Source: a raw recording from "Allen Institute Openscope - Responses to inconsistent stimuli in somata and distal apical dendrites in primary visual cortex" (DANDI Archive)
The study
Mice were habituated to head-fixation on a running disc and to repeating, consistent visual sequences. Inconsistent events were then introduced over several imaged sessions. The authors recorded pyramidal neurons of primary visual cortex in one of four planes (cell bodies or distal apical dendrites, layer 2/3 or layer 5) to ask how responses to such events change with experience.

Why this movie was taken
It is one of 50 sessions collected for that comparison, not chosen for what it shows, and may be uneventful. Two-photon imaging shows layer 2/3 cell bodies, 175 µm deep, in an awake 84-day-old female (Cux2-CreERT2;Camk2a-tTA;Ai93). Grey level is GCaMP6f fluorescence, brighter when calcium rises. Squares flow leftward at 50 degrees/s throughout; from 15.6 to 18.6 s, 25% of them reverse. The mouse is almost stationary; mean pupil diameter per 2 s ranges from 0.35 to 0.58 mm. One panel, 160 frames about 0.3 s apart, 0 to 47.47 s; pixels 0.781 µm, field about 383 by 389 µm. Each frame averages 9 raw frames, so faster changes are blurred. Authors' motion correction, light smoothing, fixed contrast; orientation may be rotated or mirrored.

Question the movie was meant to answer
Does fluorescence of layer 2/3 cell bodies change around the inconsistent flow, and if so, in which cells and when?

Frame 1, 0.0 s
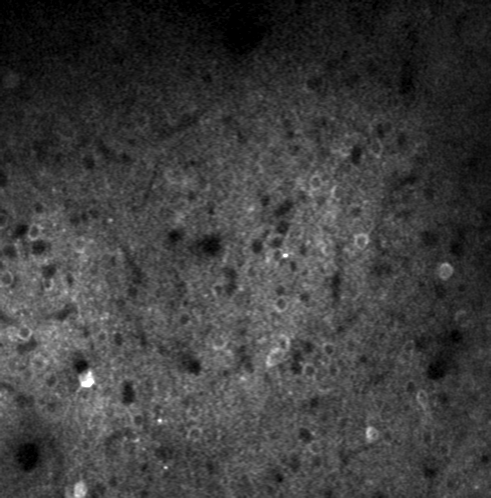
Excitatory neurons of layer 2/3 in primary visual cortex are resting or firing sparsely here while the squares flow consistently leftward. The Cux2 and Camk2a drivers restrict GCaMP6f to these pyramidal cells. Spikes open voltage-gated calcium channels, and calcium binding brightens the sensor; in other work GCaMP6f rises within about a tenth of a second and decays over several tenths, so bursts outlast spikes.

Most visible somata are dim rings, because the sensor fills the cytoplasm but is largely kept out of the nucleus. Between them, dendrites and axons form a grainy neuropil glow. Dark gaps are blood vessels and probably unlabelled interneurons or glia.

A few cells stand out. One very bright soma, abutting a dark gap and apparently giving off a thin process, may be firing; several others look filled rather than ringed, which could instead mean sensor has entered the nucleus. A single frame cannot separate high calcium from high expression.

These cells combine feedforward visual drive with feedback from higher areas, shaped by local inhibition. When a quarter of the squares reverse at 15.6 s, the change could engage cells preferring the opposite direction, or cells signalling a mismatch with expectation. The frames until then supply the baseline.

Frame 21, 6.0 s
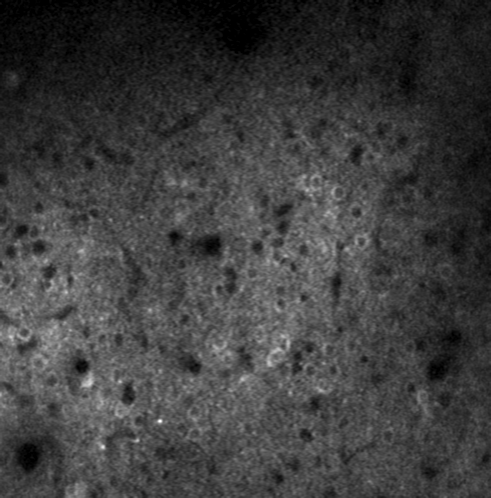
Individual pyramidal cells are firing in brief, separate episodes while the flow stays consistent. The very bright soma beside the dark gap fades by 2.1 s, brightens again around 3.9 to 5.1 s and is dim at 6.0 s, so its brightness was largely calcium rather than high expression; it is probably bursting repeatedly. A soma near the lower edge peaks at about 2.1 s, fades, and partly recovers at 3.9 s.

On the right, two filled-looking somata lose most of their signal within a second. This argues against the nuclear-sensor explanation, since nuclear calcium usually clears slowly. A neighbour that was faint at first flares as a bright ring at 0.9 s and is faint again by 2.1 s, as expected after a short burst.

These episodes are not synchronous, and the neuropil stays nearly steady, so no shared drive is evident. Two touching somata stay bright, perhaps from higher expression. This spontaneous-looking variability sets the bar: one flash near 15.6 s would not by itself show a response to the reversal.

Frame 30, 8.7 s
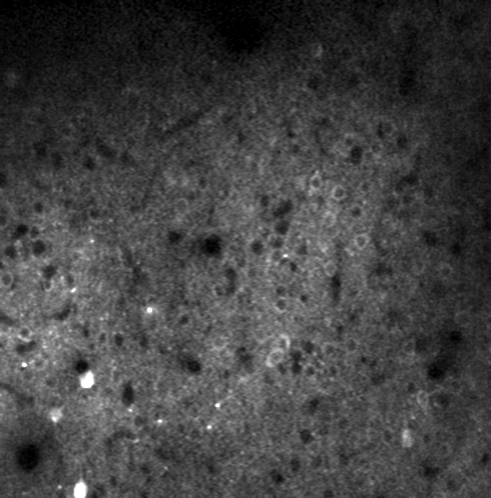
Two pyramidal cells now fire much harder than before, although the flow has not changed. The soma beside the dark gap is dim until 7.8 s, then at 8.1 s saturates with a fan of dendrites lit below it and thinner processes beyond the gap. So steep a rise probably reflects a dense run of spikes invading the dendrites and opening their calcium channels; the fan is dark again by 8.7 s while the soma stays bright. The soma at the lower edge, faint at 7.8 s, rises in the same frame at 8.1 s and saturates by 8.4 s with a process lit. Shared input could explain the pairing, but so could chance; the neuropil stays nearly steady.

Other episodes are brief: one soma lights up with its dendrites at 6.6 s and is dark by 7.2 s. Scattered small puncta at 8.7 s are probably active dendrites or axons crossing the plane, some perhaps apical dendrites of deeper labelled cells; one punctum that persists throughout may simply be bright sensor.

The smaller of the two touching somata bursts from 7.5 to 8.1 s, so expression alone does not explain that pair, as I suggested earlier. Strong, near-coincident bursts therefore also belong to the baseline.

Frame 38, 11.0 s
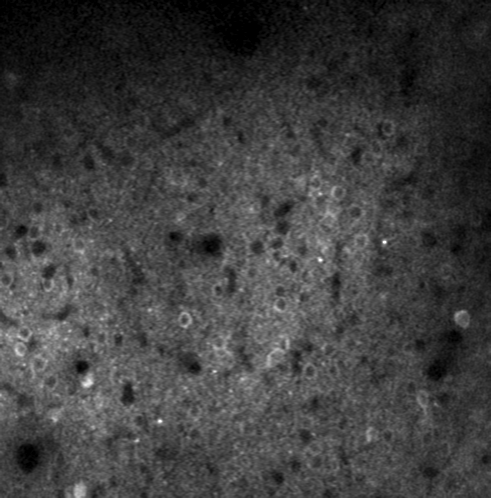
Firing passes between individual pyramidal cells while the flow remains consistent. The soma beside the dark gap dims by 9.6 s, flares again with short processes at 9.9 to 10.2 s, then fades. The lower-edge soma stays bright through that dip, so the two are not tightly locked, though both fall between 10.2 and 10.7 s. Chance overlap or loosely shared input therefore fits better than a common trigger for every burst.

A third cell, beside the dark vessel-like gap on the right, is the one that flared at 0.9 s. It is silent at 9.0 s and bright by 9.6 s with fine dendrites lit. It fades gradually through 11.0 s, slower than expected for GCaMP6f after one brief burst, so spiking probably continued at a falling rate.

At 11.0 s a bright ring appears around a formerly dark spot. That spot was the nucleus of a quiet labelled neuron, so my earlier reading of dark gaps as vessels or unlabelled cells was too broad. Most puncta seen at 8.7 s have faded. The neuropil rises only slightly, to about 5% above rest at 9.0 s, and is back by 10.2 s; the pupil is wider than before, so a mild change in arousal could contribute.

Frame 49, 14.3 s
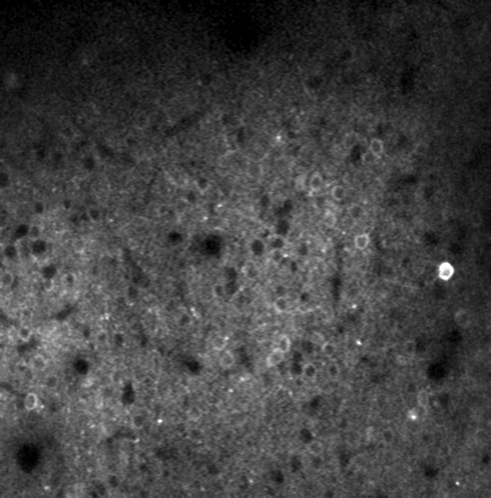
Single pyramidal cells keep firing in sparse, brief bursts, and the most intense one in these frames comes before the flow changes. A cell on the right, only a faint ring at 13.7 s, saturates the display by 14.3 s, 1.3 s before the reversal. This onset cannot be a response to it, and any lingering calcium must not be counted as one.

Another soma flares with a lit process at 12.5 s and is dim by 13.1 s, consistent with a short burst and fast decay. The soma beside the dark gap peaks at 13.1 s, whereas the lower-edge cell is brighter at 13.7 s, further weakening the case for a common trigger.

At 13.7 s a row of puncta and a short curved process light together, then largely fade. Their alignment suggests one beaded axon carrying spikes, though separate dendrites are possible; some earlier puncta may likewise have been boutons. The neuropil still shows no shared surge.

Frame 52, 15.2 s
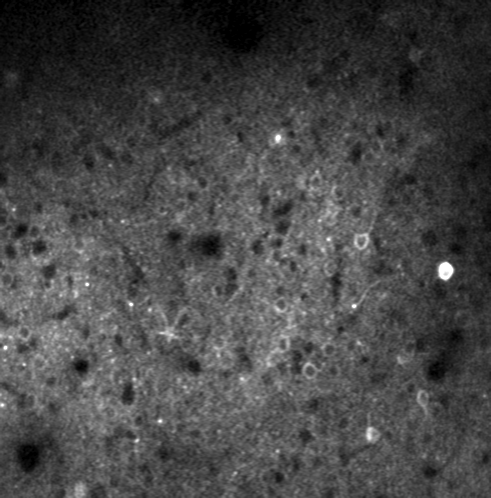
Layer 2/3 enters a shared rise in activity just before the flow changes. Away from obvious flares, the neuropil climbs from about 4% above rest at 14.3 s to about 12% at 15.2 s, in every quarter of the field, against a usual scatter of about 2%. Neuropil pools many axons and dendrites, so widespread input or firing is likely. The rise begins before 15.6 s, so the reversal did not start it. The mouse moves slightly in this period and its pupil is widening, so arousal is plausible; in other work noradrenergic and cholinergic activity precedes dilation (PMC5105162).

The strongly active cell on the right stays saturated through 15.2 s, and its dendrites light briefly at 14.6 s, probably as spikes back-propagate and open dendritic calcium channels.

At 15.2 s, a star of processes absent at 14.9 s converges on a bright point with no soma ring, probably a dendritic branch point or the edge of a soma just outside the plane. A lower-right soma lights with a thin process. A ring cell near the saturated one brightens with a dendrite in the plane and with the short curved process seen at 13.7 s, perhaps one of its branches. These cells enter the event already active.

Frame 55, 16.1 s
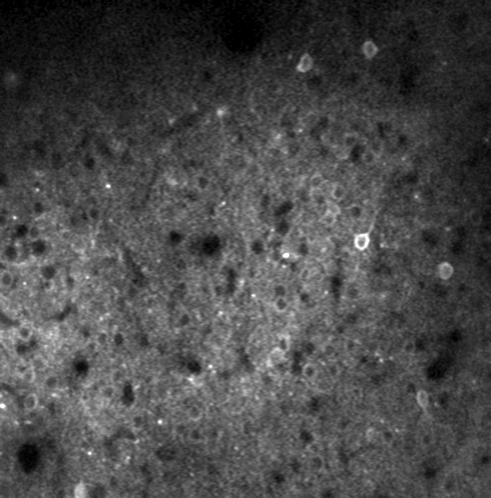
The shared rise peaks just after a quarter of the squares reverse, and several pyramidal cells join it. The neuropil, still about 10% above rest at 15.8 s, reaches about 14% at 16.1 s, the highest so far, and many small puncta light. Most of that elevation was already there at 15.2 s, so at most the last few percent could be driven by the reversal.

Two somata near the upper edge, not visible at 15.8 s, appear together by 16.1 s. The ring cell, which had dimmed at 15.8 s, brightens strongly with its in-plane dendrite, as if spikes were invading it. This timing fits visual latency plus GCaMP6f's rise, so reversed motion or a mismatch signal could be driving them; in other work V1 cells respond to perturbed flow even in still mice, more so when running (PMC8655498). Raised arousal or chance remain possible, especially for the ring cell, already active at 15.2 s.

Meanwhile the saturated cell is dimming by 15.5 s and keeps fading to 16.1 s; this probably reflects calcium clearance after spiking slowed, rather than suppression. The star of dendrites is gone by 15.8 s, and the lower-right soma has nearly faded. The lower-edge cell brightens at 15.8 s, but it burst repeatedly during baseline.

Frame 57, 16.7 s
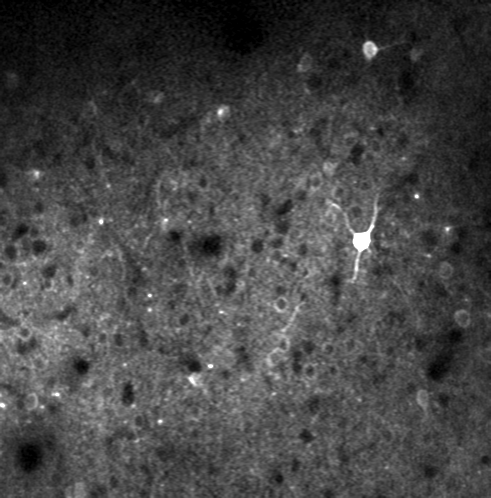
More pyramidal cells are active at once than at any earlier time, about a second after the reversal. Ten or so soma-sized patches are lit at 16.4 to 16.7 s, against six or fewer in any earlier frame, while the neuropil eases from its peak to about 10% above rest. The larger number of active cells follows the reversal, but it rides on a shared rise that began before it, so visual drive and arousal cannot be separated here.

The ring cell fires the strongest burst. Its soma saturates the display by 16.4 s, and by 16.7 s three dendrites are brightly lit. Spikes probably invade the dendrites within milliseconds, so this slower brightening reflects calcium building up over repeated spikes. The dendrites run within the imaging plane, so they are probably basal or oblique.

The two upper-edge cells, which appeared together, now diverge: one brightens with a thin process while the other fades by 16.7 s. A soma beside a dark gap and a bright spot with fine processes peak at 16.4 s, then dim. The earlier saturated cell on the right keeps fading.

Responses therefore differ in duration from cell to cell. The ring cell's sustained firing fits drive from the reversed squares or mismatch, but its pre-reversal activity leaves other causes open.

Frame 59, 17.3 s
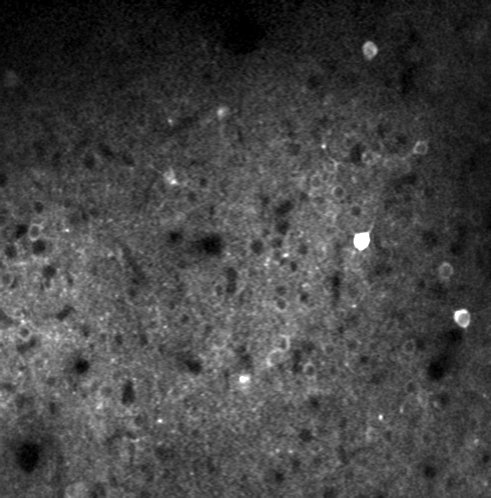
The ring cell still holds high calcium 1.7 s after the reversal, although its firing may be easing. Its soma stays saturated, while its three dendrites thin and fade at 17.0 s and only a stub remains at 17.3 s. Thin dendrites clear calcium faster than a soma because they have more membrane per volume. However, the lower dendrite also changes course at 17.0 s, with a bright bleb beside it. Sideways movement is negligible, but a small depth shift may contribute, and could also explain some puncta and processes I earlier read as activity.

A second strong burst begins later: the soma beside the vessel-like gap on the right, a faint ring at 16.7 s, flares with fine processes by 17.0 s and dims slightly by 17.3 s. This cell also fired at 0.9 and 9.6 s, so a slow response or another spontaneous burst is possible. The brighter upper-edge cell peaks at 17.0 s and is fading by 17.3 s, while fainter somata appear. The neuropil is declining but still about 8% above rest, so the shared rise outlasts most single bursts; the pupil stays wide.

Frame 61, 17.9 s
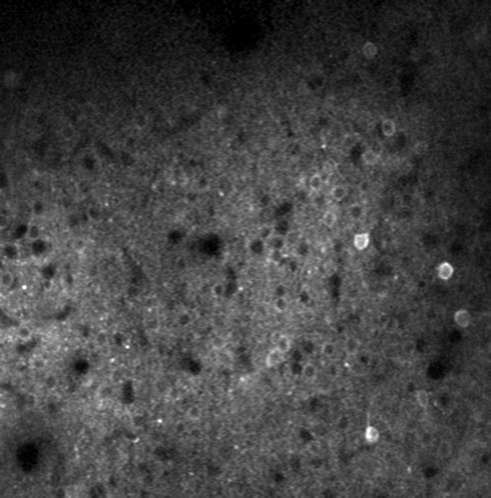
The ring cell's burst is ending while the squares are still reversed. Its soma has dropped below display clipping by 17.6 s, showing its nucleus again, and is much dimmer at 17.9 s with no dendrite lit. This fits GCaMP6f clearing after spiking slowed or stopped. If the reversal drove this cell, the response was transient, perhaps cut short by adaptation or inhibition, rather than lasting as long as the reversed motion. The cell beside the vessel-like gap fades to a faint ring over the same interval, so its late episode was brief, and the upper-edge cell keeps fading.

Activity passes to two cells that were already bursting before the reversal. The right-hand cell that saturated from 14.3 to 15.2 s had fallen to a faint ring, and it brightens again by 17.9 s. The lower-right soma with a thin process is the one active at 15.2 s. They restart about 2 s after the reversal, too late for a simple onset response, and both also burst under consistent flow. The neuropil sinks to about 4% above rest, so the shared rise is ending before the reversed motion does.

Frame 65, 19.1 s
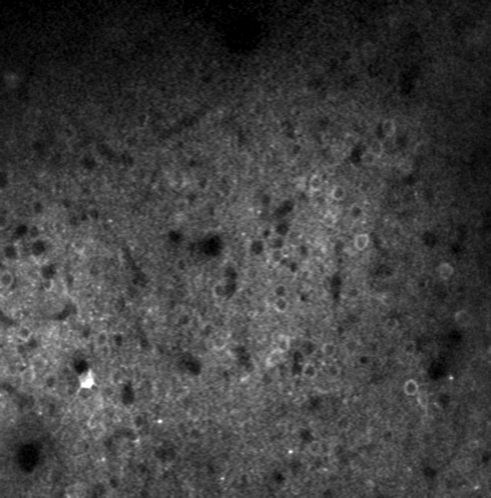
Pyramidal cells fire in brief, separate bursts across the end of the reversal at 18.6 s, while the shared rise dies away. The neuropil falls from about 5% above rest at 18.2 s to its resting level by 19.1 s, with no new rise when consistent flow returns. The ring cell keeps clearing calcium and settles to a plain ring by 19.1 s. The two cells bright at 17.9 s also fade; the lower-right one and its process are nearly gone by 18.2 s, so that episode was very short.

A different cell near the upper right flares with short processes at 18.5 s and is a faint ring by 19.1 s. Its onset appears too early to be driven by the return to consistent flow.

At 19.1 s two others appear: the repeated baseline burster beside the dark gap, and a ring in the lower right. The burster had been quiet since about 13.4 s, its longest silence so far, spanning the shared rise and the reversal. Inhibition could have held it off, and its restart half a second after consistent flow returns could be a response, but its irregular bursting makes coincidence plausible. Puncta flash at 18.2 s, perhaps boutons or dendrites.

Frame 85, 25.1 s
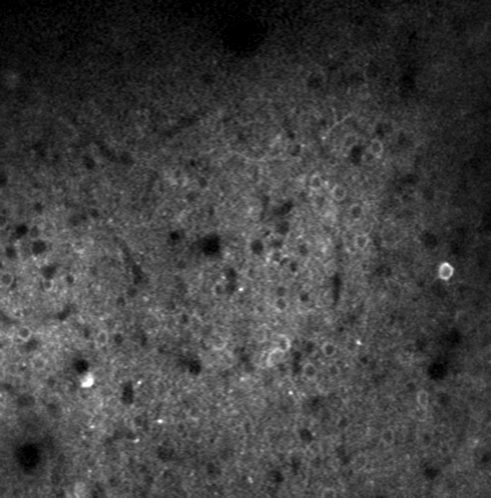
The burster beside the dark gap fires its most extensive burst so far almost 3 s after the reversal ended. Its soma rises at 21.2 s and at 21.5 s saturates with a full fan of dendrites and thinner processes beyond the gap, then stays bright through 23.0 s and partly recovers at 24.8 to 25.1 s. The lower-edge cell is silent throughout, so the two do not need each other. The burster's flare at 19.1 to 19.4 s now looks more like its own repeated bursting than a response to the flow's return. The lower-right ring of 19.1 s is faint by 20.0 s.

The ring cell brightens again, modestly, at 20.3 to 20.6 s together with the short curved process seen with it at 15.2 s. Its activity therefore recurs under consistent flow.

At 22.1 s a cell among the upper-right rings saturates with a thin process lit, and little remains at 23.0 s, consistent with a short, intense burst. A nearby ring saturates with short processes at 22.7 s. The right-hand cell that saturated at 14.3 s fires again by 25.1 s. Neighbouring rings hold steady, which argues against a depth shift. The neuropil stays within about 3% of rest.

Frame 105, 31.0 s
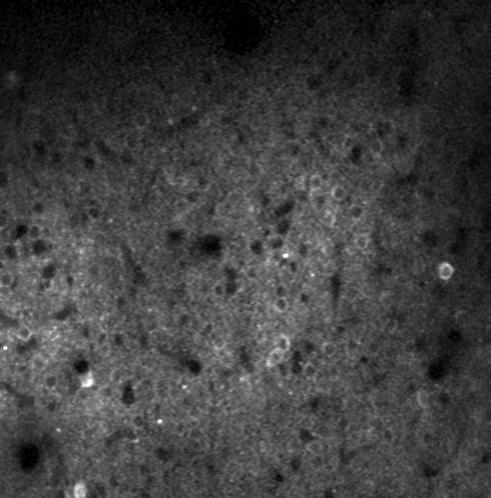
Layer 2/3 pyramidal cells keep firing sparsely under consistent flow, mostly on their own schedules. The right-hand cell that saturated before the reversal is active at 25.1 s, dim at 26.0 to 27.2 s, bright at 28.1 s, faint at 29.0 to 30.2 s and bright again at 31.0 s. Its bursts recur without any change in flow direction.

The soma beside the dark gap flares at 26.9 s, then at 28.4 s saturates with part of its dendritic fan lit and stays bright past 29.0 s. That burst starts just 0.3 s after the right-hand cell's, so shared input is possible there, but at 31.0 s and 26.9 s one brightens with little change in the other.

Two cells fire briefly: a triangular soma with a lit process at 26.0 s, and another with fine processes at 27.8 to 28.1 s. A lower-right soma peaks at 26.3 s with a process and stays visible to 29.0 s with several smaller rises, so it kept spiking. Two upper-right rings brighten together at 29.0 s, and a cell near the left edge fires at 30.5 s.

This ongoing activity again makes isolated flares after the reversal weak evidence of a response; the neuropil rises only to about 4% around 25.7 s.

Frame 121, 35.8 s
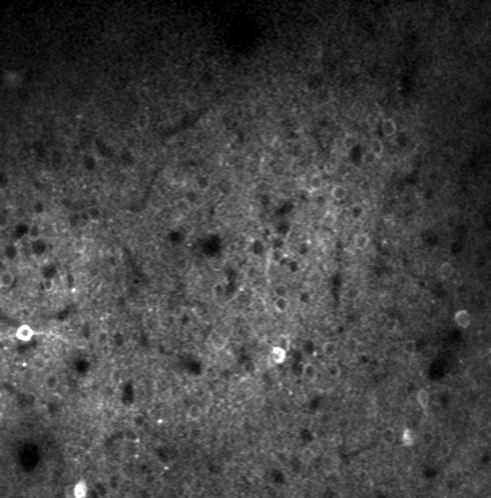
The most intense burst of this stretch comes about 14 s after the reversal ended, with the flow consistent. A pyramidal cell near the left edge goes from a faint ring at 31.0 s to a bright ring by 31.9 s, then saturates with two processes lit at 32.5 s. Its dark nucleus is visible again by 33.4 s, so the filled look was probably display clipping and out-of-plane cytoplasm rather than nuclear calcium. It is faint by 34.3 s and fires again by 35.8 s. A neighbour beside a dark gap flares at 32.2 to 32.5 s, perhaps through shared input.

The repeated burster and the lower-edge cell rise together at 31.3 s, as they did at 8.1 s. The burster is dimming by 32.2 s and nearly invisible by 35.8 s. The cell beside the vessel-like gap, active at 9.6 and 17.0 s, fires again at 34.9 s. At 35.8 s the left-edge cell, the larger of the touching somata, the lower-edge cell and a lower-right soma are active together, and the neuropil is about 6% above rest.

Such a cluster, with a modest shared rise and no flow change, weakens the case that the 16.1 s group needed the reversal.

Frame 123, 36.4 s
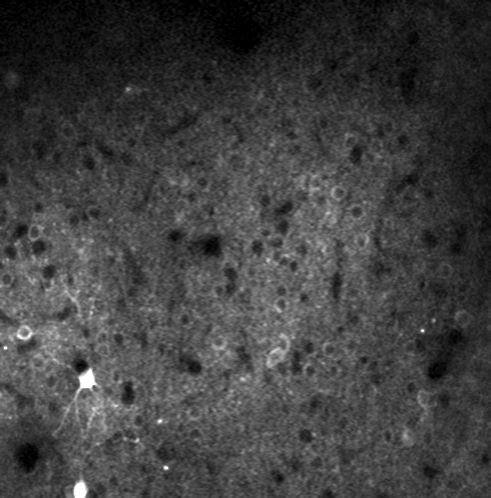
The repeated burster beside the dark gap on the left fires one of its most extensive bursts almost 18 s after the reversal ended. Its soma is invisible at 35.8 s, a faint patch at 36.1 s and saturated at 36.4 s, with several dendrites fanning away and a thinner process passing the gap on the other side. The same fan lit at 8.1, 21.5 and 28.4 s. So steep a rise probably reflects a dense run of spikes, invading the dendrites and opening their calcium channels. The fan suggests basal dendrites lying in the plane. A separate branched process lights above, as it did with the earlier bursts, so it probably belongs to this cell or to a partner that fires with it.

The 35.8 s cluster breaks up: the left-edge cell loses its lit process by 36.1 s and fades slowly, and the touching soma returns to a ring. The lower-edge cell dips, then saturates at 36.4 s with the burster. They also rose together at 8.1 and 31.3 s, so occasional shared input regains support, although the burster fired alone at 21.5 s. The neuropil falls from about 5% above rest at 36.1 s to its resting level.

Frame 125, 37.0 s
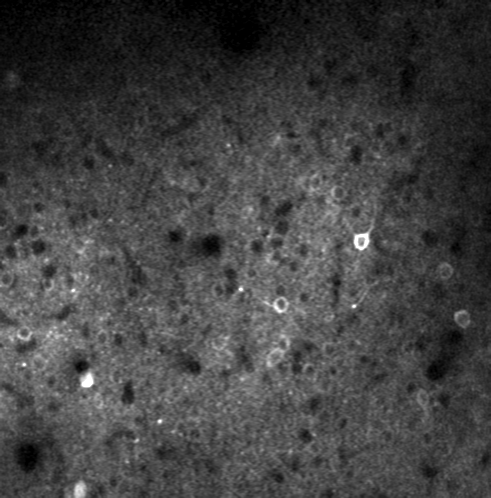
The ring cell that burst after the reversal now bursts again under consistent flow, more than 18 s after the reversed motion ended. A faint ring at 36.4 s, it brightens at 36.7 s and saturates at 37.0 s with a dendrite lit. Its nucleus stays dark, so sensor and calcium signal are mainly cytoplasmic there. A central ring cell with a thin process brightens in the same frame, and so does the bright point with a tapering process that lit with the ring cell at 15.2 and 20.6 s. The repeated pairing suggests that this process is a branch of the ring cell, or of a partner sharing its input. This cell therefore does not need reversed motion to fire.

On the left, the burster beside the dark gap loses its whole dendritic fan by 36.7 s while its soma stays saturated, then shrinks to a smaller bright core at 37.0 s. This fits spiking having slowed, with thin dendrites clearing calcium before the soma. The lower-edge cell is still saturated at 36.7 s but clearly dimmer by 37.0 s. The cell beside the vessel-like gap also brightens by 37.0 s. The neuropil shows only a small rise, about 4% at 37.0 s.

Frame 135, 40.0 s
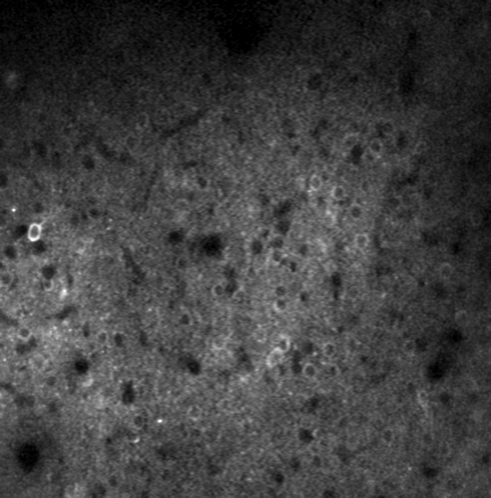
Layer 2/3 falls back toward sparse, weak activity, then a single pyramidal cell bursts, all under consistent flow more than 18 s after the reversal ended. The ring cell drops from saturation to a faint ring by 37.6 s and loses its lit dendrite. The central ring cell dims with it, and the bright point with its tapering process vanishes. Such fast loss fits short bursts followed by GCaMP6f decay. In passing, the star of processes last seen at 15.2 to 15.5 s lights strongly at 37.3 s, 0.3 s after the ring cell, and is nearly gone by 37.6 s.

The burster beside the dark gap stays active much longer: its soma dims to 37.3 s, rises again at 37.6 and 38.2 s, shrinks by 39.1 s and is only a faint patch at 40.0 s. Those new rises show that spiking continued after its dendrites went dark, so slow calcium clearance is not needed to explain the long glow. The lower-edge cell fades gradually too.

Near the left edge, a cell brightens modestly at 38.2 to 38.5 s, dims, then flares as a bright ring with a thin process at 40.0 s. It fires almost alone, and the neuropil shows no surge.

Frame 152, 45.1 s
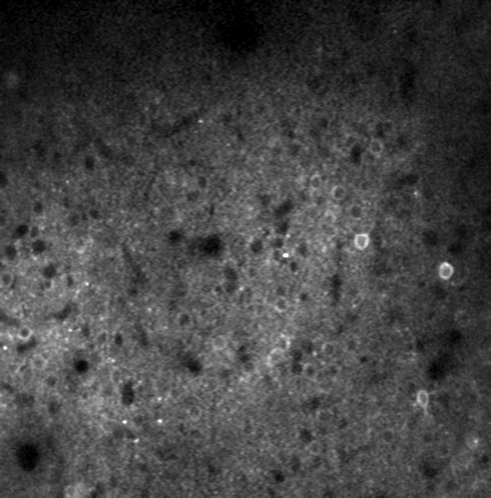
The ring cell that burst after the reversal fires a third strong burst, again with the flow consistent and about 26 s after the reversal ended. At 44.5 s it saturates with its dendrite lit, and the central ring cell and the bright point with a tapering process light in the same frame, as at 37.0 s. The same small group recurring suggests shared input or connections among these cells rather than a specific response to reversed motion.

Earlier, the left-edge cell is back to baseline by 40.9 s, and only weak rings show at 41.8 s. By 42.4 s the cell beside the vessel-like gap, barely detectable before, brightens strongly with a thin process lit. It is still very bright at 43.3 s, dim at 44.2 s and lost in the background by 45.1 s, so it probably fired repeatedly. The lower-edge cell flares with it at 42.4 s but is dim by 43.3 s, and this time the repeated burster shows no flare, so those two are at most loosely coupled.

At 45.1 s the ring cell is fading, while the right-hand cell and a lower-right soma with its process brighten and puncta appear. The neuropil has risen to about 8% above rest, so a second shared rise is starting without any flow change.

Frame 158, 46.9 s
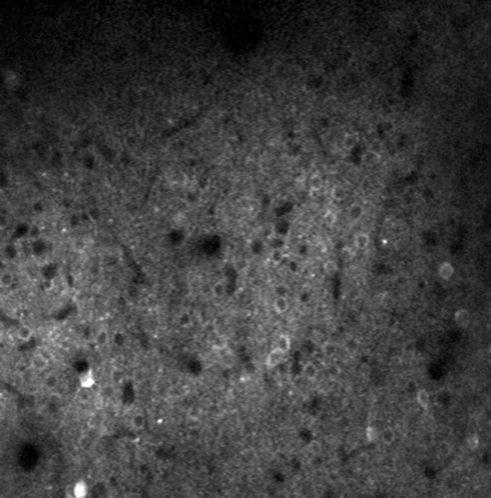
A second shared rise spreads through layer 2/3 under consistent flow, about 27 s after the reversal ended. The neuropil peaks at about 11% above rest at 45.4 s, stays 5 to 8% up to 46.3 s and is back at rest by 46.9 s. It resembles the rise around the reversal, though somewhat weaker. No flow change accompanies it, but the pupil widens markedly over these seconds, so arousal is the likelier cause. The rise around 15.2 s may have had the same origin.

Single cells fire within it. The ring cell dims by 45.4 s, while the right-hand cell stays bright, dims by 45.7 s and flares again at 46.3 s, two bursts about a second apart. A lower-right soma lights with its process at 45.4 s and is much dimmer 0.3 s later, so its firing was brief.

The lower-edge cell saturates by 45.7 s and shows branching dendrites at 46.0 s. Its soma remains bright after they fade, probably because calcium clears faster from thin branches. The burster beside the dark gap saturates only at 46.9 s, over a second later and after the shared rise has ended, so a common instantaneous trigger is unlikely.

